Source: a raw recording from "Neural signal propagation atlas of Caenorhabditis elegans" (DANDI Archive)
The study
The authors activate single head neurons of immobilized, awake C. elegans one at a time with a cell-sized two-photon spot, usually about every 30 s, while imaging calcium across the head, to measure how activity propagates between neurons and compare this with the anatomical wiring.

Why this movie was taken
It is an excerpt of one of many recordings made to build the atlas, not chosen for what it shows. The animal is a young adult, strain AML462 (wild-type background), with nuclear GCaMP6s (brighter when calcium rises) and the light-activated actuator GUR-3/PRDX-2 throughout its neurons. Left: fluorescence; small spots are neuronal nuclei. Right: dF/F against the first 7 s, orange up, blue down, saturating at +/-100%, each frame averaged with the one before. Each frame is a maximum projection of about 25 planes, so depth is lost; 2 volumes/s, 0 to 59.01 s. Stimulation was aimed at RIVL (7.5 to 8.0 s) and RMFL (38.3 to 38.8 s); a ring marks the aim from 3 s before, red during the pulse. A flash only during a pulse may be laser artefact. There is no motion or bleaching correction, so movement gives paired orange and blue edges. The view may be rotated or mirrored; scale not recorded.

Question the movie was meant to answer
Does calcium change in the targeted neuron or in other neurons after each pulse, when, where and in which direction?

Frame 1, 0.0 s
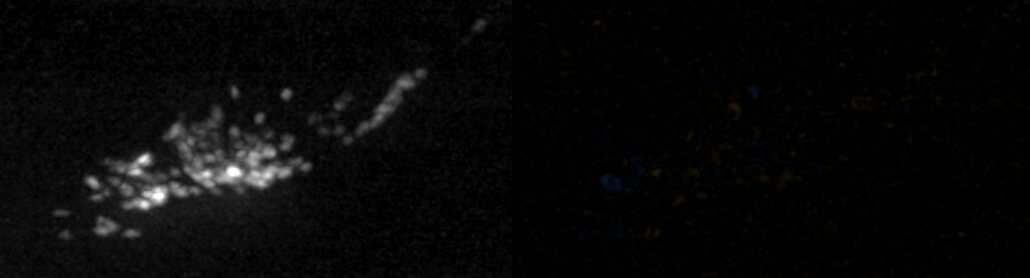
The head nervous system of *C. elegans* is filmed here, with each spot a neuronal nucleus reporting calcium through GCaMP6s. The dense crowd is probably the ganglia around the nerve ring, where most head neurons make their synapses. The line of nuclei leading away from it is probably the retrovesicular ganglion and anterior ventral cord, which would put the nose at the opposite end.

Worm neurons largely signal with graded voltage changes, which open calcium channels and release transmitter; gap junctions and neuropeptides add further routes. Nuclear calcium follows these events with some delay and smoothing. Light acting on GUR-3/PRDX-2 should depolarize one neuron, first RIVL and later RMFL. From other work, RIV neurons drive ventral head and neck bending during turns, while RMF neurons are less understood ring motor/interneurons. The test is whether either neuron's calcium rises and whether partners follow, up or down.

The network is now unstimulated and near its resting average: dF/F is faint and mottled, with no coordinated change. One nucleus in the anterior group and one at the dorsal or ventral edge of the main crowd sit slightly below their means, perhaps through spontaneous activity or small movements. Bright nuclei need not be more active, because reporter expression and overlap in depth also set brightness.

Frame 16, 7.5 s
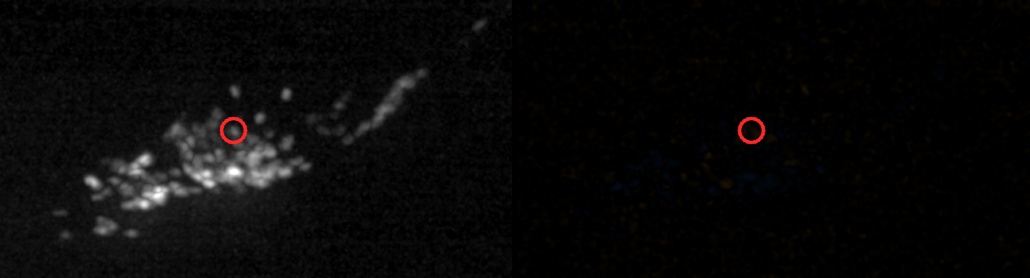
The network stays near rest until the RIVL pulse begins, giving a quiet baseline for judging what follows. The slightly low nuclei seen at the start had recovered by 1 s, and a weak rise in a small anterior group at 6 s was gone by 7.5 s. These brief departures could be spontaneous activity, noise or small shifts of the head, and none spread into a sustained response.

RIVL, a dim nucleus near the edge of the main crowd, now receives light but shows no clear calcium change. That does not mean the pulse failed: GUR-3/PRDX-2 must first convert light, probably through hydrogen peroxide, into depolarization. Calcium must then enter, reach the nucleus and bind GCaMP6s, while averaging with the preceding frame further mutes an abrupt onset. The very faint dip across parts of the ganglia is too weak and diffuse to count as inhibition by RIVL; slight bleaching or movement could produce it.

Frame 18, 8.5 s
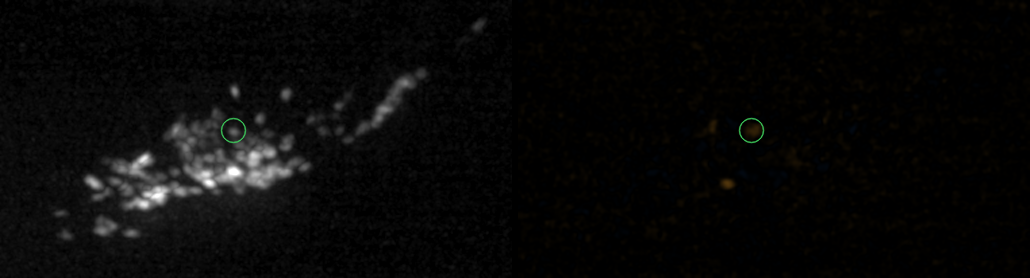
RIVL probably receives its light with at most a small calcium rise so far. Its nucleus brightens at 8.0 s, while the pulse is on, but is dimmer again by 8.5 s. The weak positive dF/F that remains may be largely carried over by averaging with the preceding frame. Since the background also lifts slightly during the pulse, stray laser light could explain much of this flash. A true GUR-3/PRDX-2 response should persist or grow as calcium enters and reaches the nucleus, so the next seconds are the real test.

One nucleus at the edge of the main crowd, on the side toward the anterior group, is now clearly but modestly above baseline. Because its rise was already faintly present at 7.5 s, spontaneous activity or a small shift is at least as likely as drive from RIVL. A weaker rise in a nucleus just anterior to RIVL is too slight to call, and the faint diffuse dip has mostly faded, which argues against inhibition.

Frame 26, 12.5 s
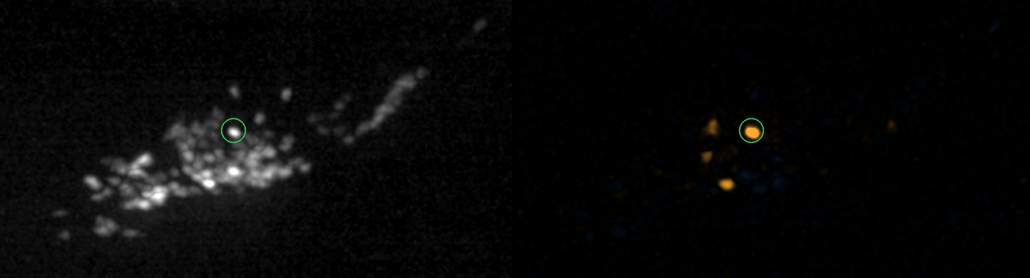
RIVL now depolarizes strongly. Its nucleus falls back to baseline by 9.0 s, so most of the flash during the pulse was probably laser light. Calcium then climbs from about 9.5 to 10 s, steepening until RIVL is among the brightest nuclei at 12.5 s, with fluorescence more than three times its resting level. A rise that begins about 2 s after the light ends and keeps building fits slow GUR-3/PRDX-2 signalling plus calcium entry and nuclear delay. Feedback from the network could help, and one trial cannot exclude coincidental spontaneous activation.

Three nuclei on the anterior side of RIVL are active with it, but two of them move first. The edge nucleus climbs steadily from the moment of the pulse and is about 70% above rest by 9.5 s, and the one just anterior to RIVL is clearly up by 9 s, both before RIVL's own lasting rise. They need not be driven by RIVL, although its voltage could have changed before its nuclear calcium did. The third, lying between them, emerges at 10.5 to 11 s and persists, so its order makes it the best candidate follower. Synapses, gap junctions or shared input could link them. The faint dips nearby are too weak to call inhibition.

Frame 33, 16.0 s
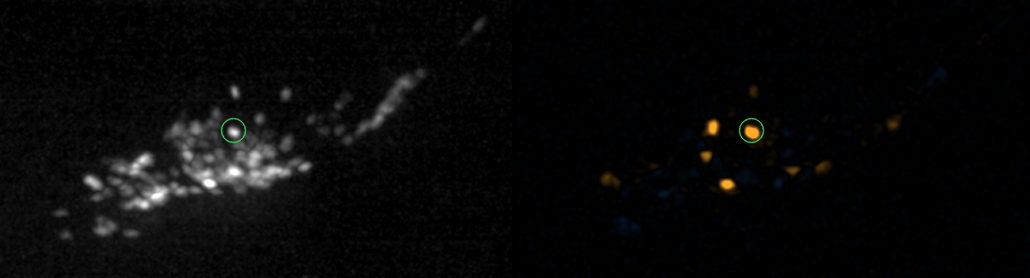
RIVL stays strongly active 8 s after its pulse, and activity is now rising in more of the head network. RIVL's dF/F remains saturated, but its nuclear fluorescence no longer climbs and only flickers around the level reached at 12.5 s, suggesting that calcium is near a plateau. The nucleus just anterior to RIVL grows most steeply, nearly saturating by 15.5 s. The one between it and the edge nucleus also strengthens, from about a third of the dF/F range to more than half, and it remains the better candidate follower because it alone started after RIVL. The edge nucleus stays high but fluctuates.

New rises appear in sequence: two nuclei at the posterior end of the main crowd from about 13 to 13.5 s, then a faint one beyond RIVL at the crowd's margin from 15 s, and one in the anterior group by 15.5 s. A nucleus near the start of the ventral cord, already faintly up, strengthens. These sparse, scattered rises lack paired edges, favouring calcium over movement. Such delays could reflect multistep synaptic or peptide signalling, or a spontaneous network shift. The weak decreases remain unconvincing as inhibition.

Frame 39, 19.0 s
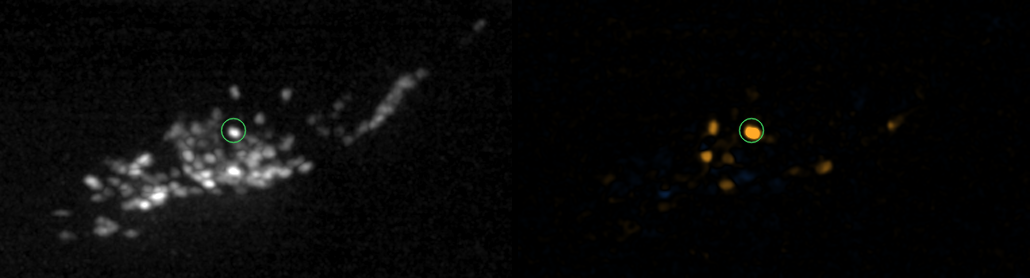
RIVL holds its calcium high more than 10 s after the light ended, while several of the neurons active with it are already declining. RIVL's nuclear fluorescence has stayed level, apart from flicker, since about 12.5 s, at three to four times rest, so this is a true plateau. Lingering GUR-3/PRDX-2 signalling or slow calcium clearance could sustain it.

The nucleus just anterior to RIVL fades from about 16.5 s to a moderate level, and the edge nucleus drops faster, to about a third of its earlier dF/F by 19 s. The nucleus between them strengthens to a peak near 17 s and then stays at roughly two thirds of the dF/F range, so its time course tracks RIVL's best. Weakening despite steady RIVL activity suggests adaptation, synaptic depression or inhibition, or partly independent activity.

One posterior nucleus and the one near the ventral cord remain raised, while the anterior rise flickers away after 17.5 s. A faint nucleus near RIVL appears from about 18 s. Two small dips within the ganglia now persist in place, making inhibition possible, though they remain weak.

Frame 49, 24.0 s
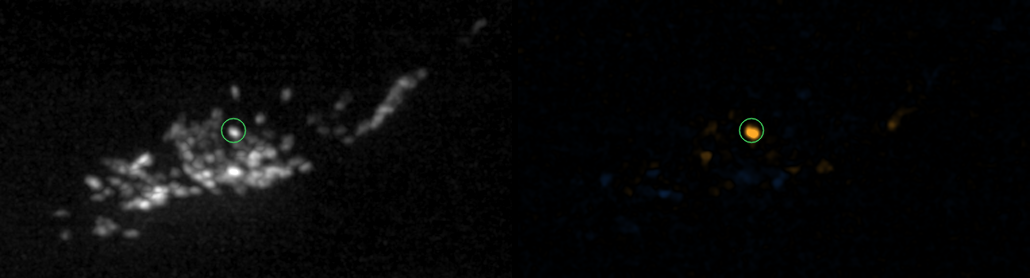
RIVL is past its peak: its nucleus dims at about 20 to 21 s and is clearly dimmer at 24 s than at 19 s, although dF/F remains at the top of its range and hides the fall. Calcium clearance is probably starting to outpace entry as GUR-3/PRDX-2 signalling wanes, but RIVL still stands about three times above its resting fluorescence 16 s after its pulse.

The neurons that rose with it decline sooner and one by one. The nucleus just anterior to RIVL fades to a faint trace by 21.5 s. The edge nucleus holds until 20.5 s, then drops quickly. The nucleus between them weakens but is still modestly raised at 24 s, so it remains the best match to RIVL. Staggered endings suggest adaptation or different inputs rather than one shared drive. The posterior and ventral-cord nuclei also weaken, and the faint rise near RIVL has gone.

The anterior-group nucleus that rose near 16 to 17.5 s now swings the other way, falling below its resting level from about 22.5 s. This resembles a calcium fall after excitation more than bleaching, since most nuclei keep their brightness. Two weak dips below RIVL's neighbours also stay in place, and mild inhibition there is possible but unproven.

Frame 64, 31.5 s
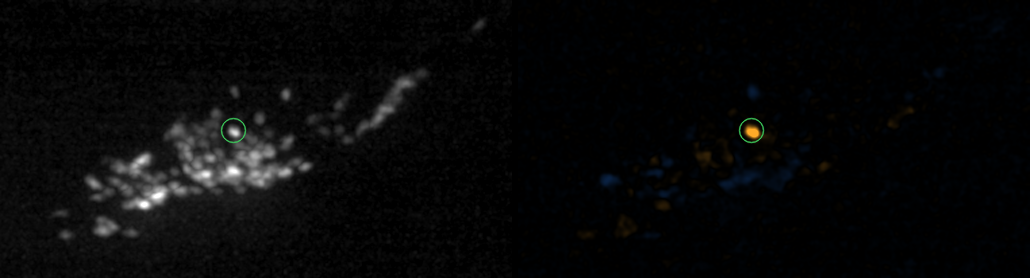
RIVL keeps its calcium high more than 23 s after its pulse. Its nucleus dims little between 24 and 31.5 s, and its dF/F stays saturated, so the decline I inferred at 24 s has slowed or stalled. Persistent depolarization, from lingering GUR-3/PRDX-2 signalling or RIVL's own currents, or slow calcium clearance could explain this.

The activity accompanying RIVL keeps fading: the nucleus between the two earlier-rising ones loses its distinct rise, the posterior nuclei weaken to traces, and the ventral-cord nucleus stays only weakly raised. Prolonged RIVL calcium therefore does not hold these neurons up.

Decreases now become real and larger. The anterior-group nucleus keeps sinking, to roughly 40% below rest, and the isolated nucleus beyond RIVL joins it from about 26 to 28 s. From about 28.5 s the edge nucleus, so active after the RIVL pulse, also sinks below its own resting level. The three stay in place without paired rises, and most other nuclei hold their brightness, so neither drift nor bleaching explains them. A broader, weaker dip along the same edge is harder to interpret. All began 15 s or more after the RIVL pulse, so an undershoot after excitation, delayed inhibition or a network shift is likelier than direct inhibition by RIVL.

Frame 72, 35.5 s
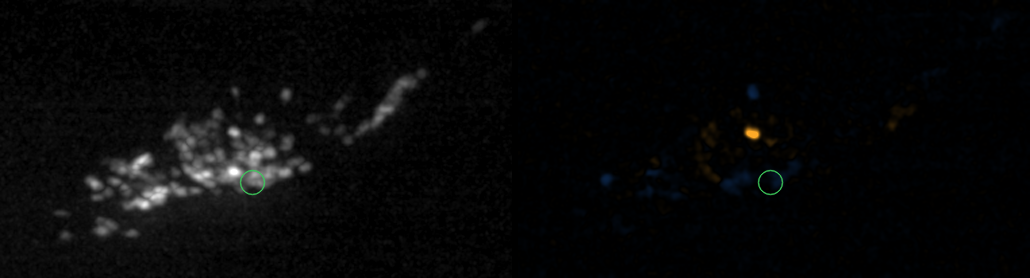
RIVL is still far above baseline 28 s after its pulse began, but its calcium now seems to be falling again. Its nucleus dims between 32 and 35.5 s and its dF/F patch is smaller at the end, though the centre remains near saturation. The final step down rests on one frame, but the trend suggests that clearance is again outpacing entry, and that the stall at 31.5 s was a pause in a slow decay.

No new follower joins. The isolated nucleus beyond RIVL and the one in the anterior group stay at little more than half their resting brightness, and the edge nucleus keeps sinking, to about a third below rest. Bleaching is too small across the other nuclei to explain this, so these neurons have probably lost calcium that they held at rest. The broad dip along the edge of the crowd partly breaks up. Faint rises form a thin arc on its anterior side. The head has hardly moved sideways, so weak calcium rises are more likely than drift, although a shift in depth is possible.

RMFL, the next target, lies at that edge, dim and unstimulated. It shows no rise, but the falling neighbours and RIVL's lingering activity mean its response will not start from a fully rested network.

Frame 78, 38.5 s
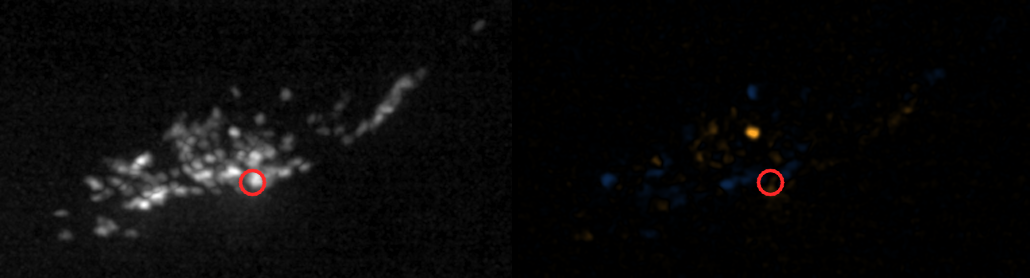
RMFL is receiving its light, but the frames do not yet show that its calcium has risen. Its nucleus is unchanged through 38.0 s, then brightens abruptly at 38.5 s, during the pulse, with a diffuse glow around it and only a trace of positive dF/F. Like RIVL's early flash, this is probably mostly laser light. Actuator signalling and calcium entry took about 2 s to register in RIVL, so a true response should outlast the pulse.

RIVL is still strongly raised 31 s after its own pulse, but its nucleus dims slightly and its dF/F centre is less intense by 37.5 to 38.5 s, supporting slow calcium clearance over a stable plateau.

The isolated nucleus beyond RIVL and the one in the anterior group remain at about half their resting brightness, and the edge nucleus, on RMFL's anterior side, has fallen almost as far. Faint rises along the ventral cord flicker, and the nucleus just anterior to RIVL creeps upward again. All of these precede the light, so they cannot be effects of RMFL.

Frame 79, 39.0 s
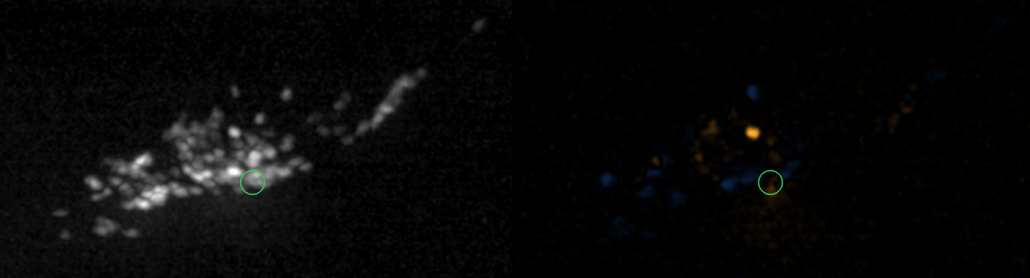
RMFL shows no clear calcium response in the first half-second after its light ends. Its nucleus, bright during the pulse, is back among its dim neighbours by 39.0 s. Calcium clearance from a nucleus and release from GCaMP6s would probably be slower than that, so this supports my reading of the flash as mostly laser light. The faint positive dF/F around RMFL spreads beyond the ganglia, where there are no labelled nuclei, and is best explained by stray light carried over from the preceding frame.

This does not rule out activation: RIVL's flash also vanished before its calcium climbed about 2 s later, so GUR-3/PRDX-2 signalling in RMFL may still be building.

No partner responds yet. RIVL remains strongly raised, and the low calcium of the edge nucleus near RMFL and of the isolated nucleus beyond RIVL continues from before the pulse. The faint rises around RIVL's anterior side also predate it.

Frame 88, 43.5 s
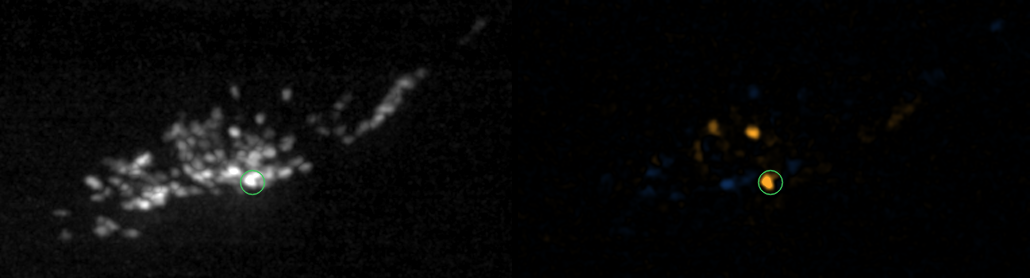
RMFL now responds strongly: its calcium stays at baseline through 41 s, is detectable by 41.5 to 42.0 s, and reaches the top of the dF/F range by 43.5 s as its nucleus becomes one of the brightest in the ganglia. The roughly 3 s lag after the light ends rules out stray laser light and resembles RIVL's delayed climb. It fits slow GUR-3/PRDX-2 signalling followed by calcium entry into the nucleus, although a single trial cannot exclude spontaneous activation.

No convincing follower has appeared yet. The nucleus just anterior to RIVL, active after the first pulse too, strengthens to a peak near 41.5 s and then eases. It was already raised at 39 s and grew before RMFL's visible rise, so ongoing network activity is at least as likely a cause. The edge nucleus near RMFL, low since before the pulse, stays low.

RIVL remains raised but is weaker at 43.0 to 43.5 s, continuing its slow, uneven decay. The anterior-group nucleus returns close to baseline and the isolated one partly recovers from about 41 s, just before RMFL's own climb. Their earlier falls were therefore reversible calcium changes, not bleaching.

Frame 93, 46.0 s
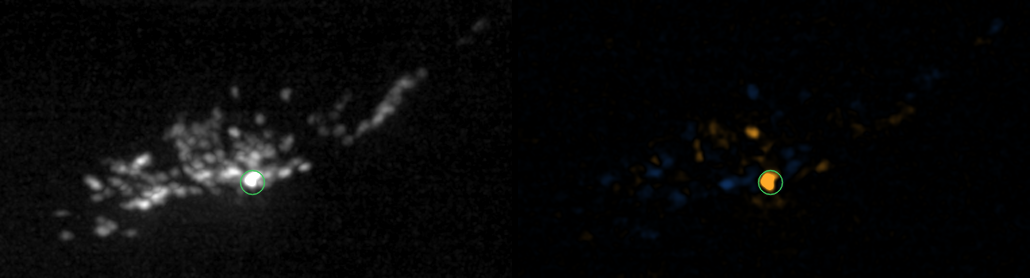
RMFL's calcium keeps rising and then stays high more than 7 s after its light ended. Its raised area expands until about 45 s and then changes little, but saturated dF/F cannot show whether calcium has truly plateaued. As with RIVL, lingering GUR-3/PRDX-2 signalling and slow clearance could sustain it. A patch immediately beside RMFL does not rise, which argues against broad activation of its neighbours. The faint glow beyond the ganglia is probably scattered light from this bright nucleus.

One possible follower emerges: a nucleus at the posterior end of the main crowd rises modestly from about 45 s and persists to 46 s. The order fits drive from RMFL, but this same nucleus also rose after RIVL's pulse, so shared network activity remains possible.

The nucleus anterior to RIVL fades while RMFL strengthens, weakening its case as a follower. RIVL itself weakens again by 46 s. The edge nucleus on RMFL's anterior side sits at less than half its resting brightness. It began to fall before the pulse, which argues against inhibition by RMFL as its origin.

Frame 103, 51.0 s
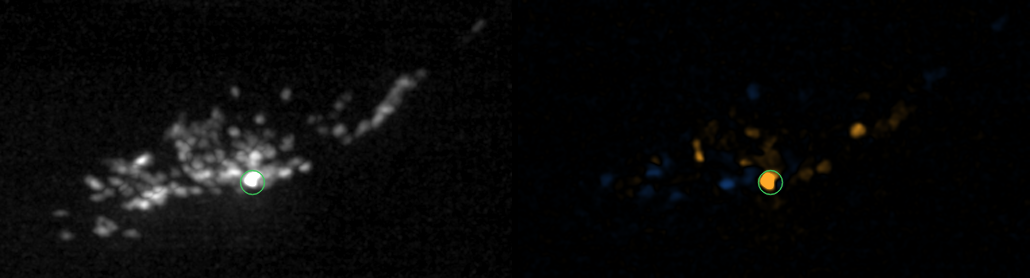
Two possible followers of RMFL now emerge. A nucleus between the main crowd and the ventral cord, barely above baseline at 46 s, climbs fairly steadily to a clear rise by 51 s. A nucleus at the crowd's anterior edge strengthens over the same seconds, from about 48 s, and is nearly as strong by 51 s, but it had been creeping up since before the RMFL pulse, so the near-cord nucleus is the cleaner candidate. Both stay compact, with no paired decrease, favouring calcium over drift. Their rises follow RMFL's by several seconds, which could reflect slow synaptic buildup, intermediate neurons or neuropeptides. A different nucleus near the cord rose after RIVL's pulse, so shared network activity or a spontaneous change remains possible.

RMFL's calcium stays high 12 s after its light ended, still saturated. The posterior nucleus I proposed at 46 s persists without growing, and a fainter neighbour joins it. The broad, faint rise between RMFL and RIVL may be scattered light from RMFL.

RIVL's calcium falls unevenly after about 48 s and is only weakly raised by 51 s, finally approaching baseline. The edge nucleus stays at less than half its resting brightness, and the isolated and anterior-group nuclei, which had partly recovered, slip down again.

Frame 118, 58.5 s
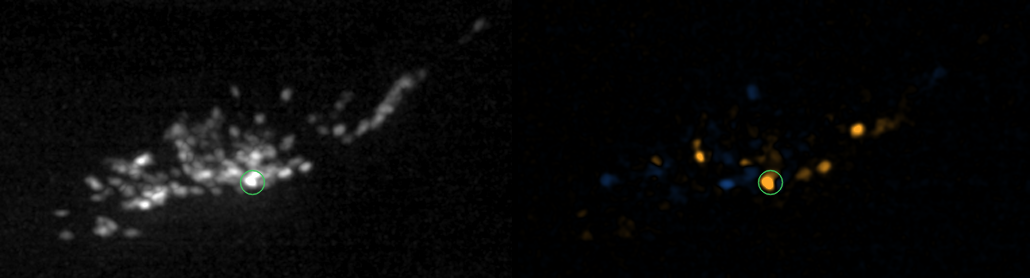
RMFL keeps its calcium high nearly 20 s after its light ended, but its raised area shrinks gradually after about 51 to 52 s. Calcium has probably passed its peak, although saturated dF/F hides the size of any fall. As in RIVL, slow clearance or lingering GUR-3/PRDX-2 signalling could explain the long response.

Two candidate followers are now about equally strong. The nucleus between the main crowd and ventral cord climbs until about 53.5 s, eases for a second or two, and then holds near the top of its range, at roughly three times its resting brightness. The nucleus at the crowd's anterior edge reaches a similar level, nearly saturating by 56 to 58 s. The near-cord one remains the better candidate because it was flat before the RMFL pulse, whereas the anterior-edge one had already begun to creep up. One trial cannot separate synaptic or peptide drive from spontaneous activity. The posterior nucleus also gains over the last few frames, so it remains possible.

RIVL rebounds briefly near 52 to 53 s, then falls to a trace by 55 s and stays there, so its decay did not follow these neurons upward. The edge nucleus and the isolated nucleus remain well below rest, with no clear new inhibition.

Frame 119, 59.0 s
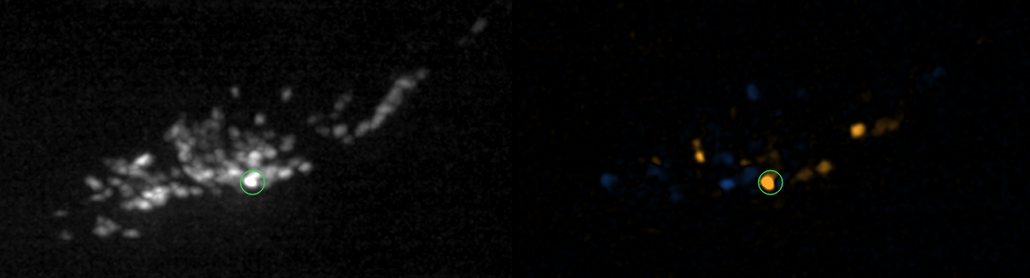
RMFL stays strongly active as the recording ends, more than 20 s after its light, and its two strongest candidate followers, the nucleus between the main crowd and the ventral cord and the one at the crowd's anterior edge, also stay high. The posterior nucleus remains moderately raised but slips back from its level at 58.5 s. Faint rises at the anterior tip vanish together while many anterior nuclei blur or change outline, which fits a slight head shift in depth better than a shared calcium fall. RIVL stays near baseline. The edge nucleus, active after the RIVL pulse, ends at less than half its resting brightness, and the isolated and anterior-group nuclei end about 40% below theirs.

Both targets therefore showed a rise delayed by 2 to 3 s and lasting many seconds, which supports slow GUR-3/PRDX-2 activation. Possible followers were few, and their rises were staggered. The decreases are too large and too selective to be bleaching, but they began long after RIVL's pulse and before RMFL's, so they are not convincing evidence of inhibition by either target. With one pulse per neuron, and RIVL still raised when RMFL was stimulated, direct drive cannot be separated from polysynaptic or peptide signalling, or from spontaneous activity; repeated trials would be needed.

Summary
Head neurons of *C. elegans* signal largely through graded voltage changes that admit calcium and release transmitter. Here, light on GUR-3/PRDX-2 was meant to depolarize one neuron at a time, with nuclear GCaMP6s reporting calcium. The network stayed near rest until the RIVL pulse (7.5 s). After a brief flash, probably mostly laser light, RIVL's calcium climbed from about 9.5 to 10 s and saturated dF/F by 12.5 s. Its nucleus held three to four times its resting brightness until about 19 s, then decayed slowly to a trace by 55 s. Three nuclei anterior to RIVL were active with it, two of them rising before it, and scattered others joined by 16 s; most had faded by 31.5 s while RIVL stayed high. Three nuclei then sank well below rest from about 22 to 29 s. RMFL, lit at 38.3 s, repeated the pattern: flash, baseline through 41 s, then a steep rise lasting to the end. A nucleus between the main crowd and the ventral cord climbed from 46 to 53.5 s and stayed high, and one at the crowd's anterior edge rose almost as strongly. The long responses probably reflect lingering actuator signalling and slow calcium clearance.

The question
The movie answers this partly. Calcium clearly rose in both targets 2 to 3 s after the light: RIVL from about 9.5 to 10 s (12.5, 16.0 s) and RMFL from about 41.5 to 42 s (43.5, 59.0 s). The flash alone is no response: in another recording of this dataset a target, IL1DL, flashed as brightly and showed no later rise. Other neurons also rose. After RIVL, the only anterior partner that started after it was the nucleus between the other two (from 10.5 s); the edge nucleus was already climbing at the pulse, and the one just anterior to RIVL by 8.5 to 9 s. Posterior, anterior-group and near-cord nuclei followed by 16.0 s. After RMFL, the main rises were the nucleus near the ventral cord and the anterior-edge one (51.0, 59.0 s), with a weaker posterior one. Propagation is plausible but unproven. The edge, isolated and anterior-group nuclei fell to roughly half their resting brightness, too much for bleaching, since the typical nucleus changed by only about 2%. These falls began 15 s or more after RIVL's pulse and before RMFL's, and decreases are also common in other recordings of the dataset, so inhibition by either target is not shown. Single pulses and RIVL's lingering activity limit attribution.

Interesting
1. The isolated nucleus beyond RIVL and one in the anterior group vary together: low at 0 s, raised near 16 s, sinking from 22 to 28 s, partly recovering from 41 s, and low again at 59.0 s. Their smoothed traces correlate at about 0.9, and at about 0.66 after slow trends are removed, more than 95% of nucleus pairs. They may share a gap junction or an input independent of the targets. Confidence is moderate, because the size of their recoveries differs. Identifying both, then correlating them in unstimulated and *unc-7* or *unc-9* innexin-mutant worms, would test this.

2. The edge nucleus active at 16.0 s is the same one that later forms the dip near RMFL: the rise and the fall share one position. Its calcium drops below rest from about 28.5 s and ends less than half as bright. One neuron may be undershooting after excitation, through adaptation or delayed inhibition, or may have been active at rest and then silenced by a network shift. Confidence is high that the nucleus itself dimmed, but low about the cause. Volumetric tracking with a calcium-insensitive marker and repeated RIVL pulses would test it.

3. One posterior nucleus is raised after both pulses (16.0, 59.0 s), whereas the strongest near-cord and anterior-edge rises follow only RMFL. It could be a shared downstream neuron or reflect general arousal. Confidence is low. Repeated, randomized pulses with sham targets, plus *unc-13* and *unc-31* mutants to reduce synaptic or peptide release, would separate these.

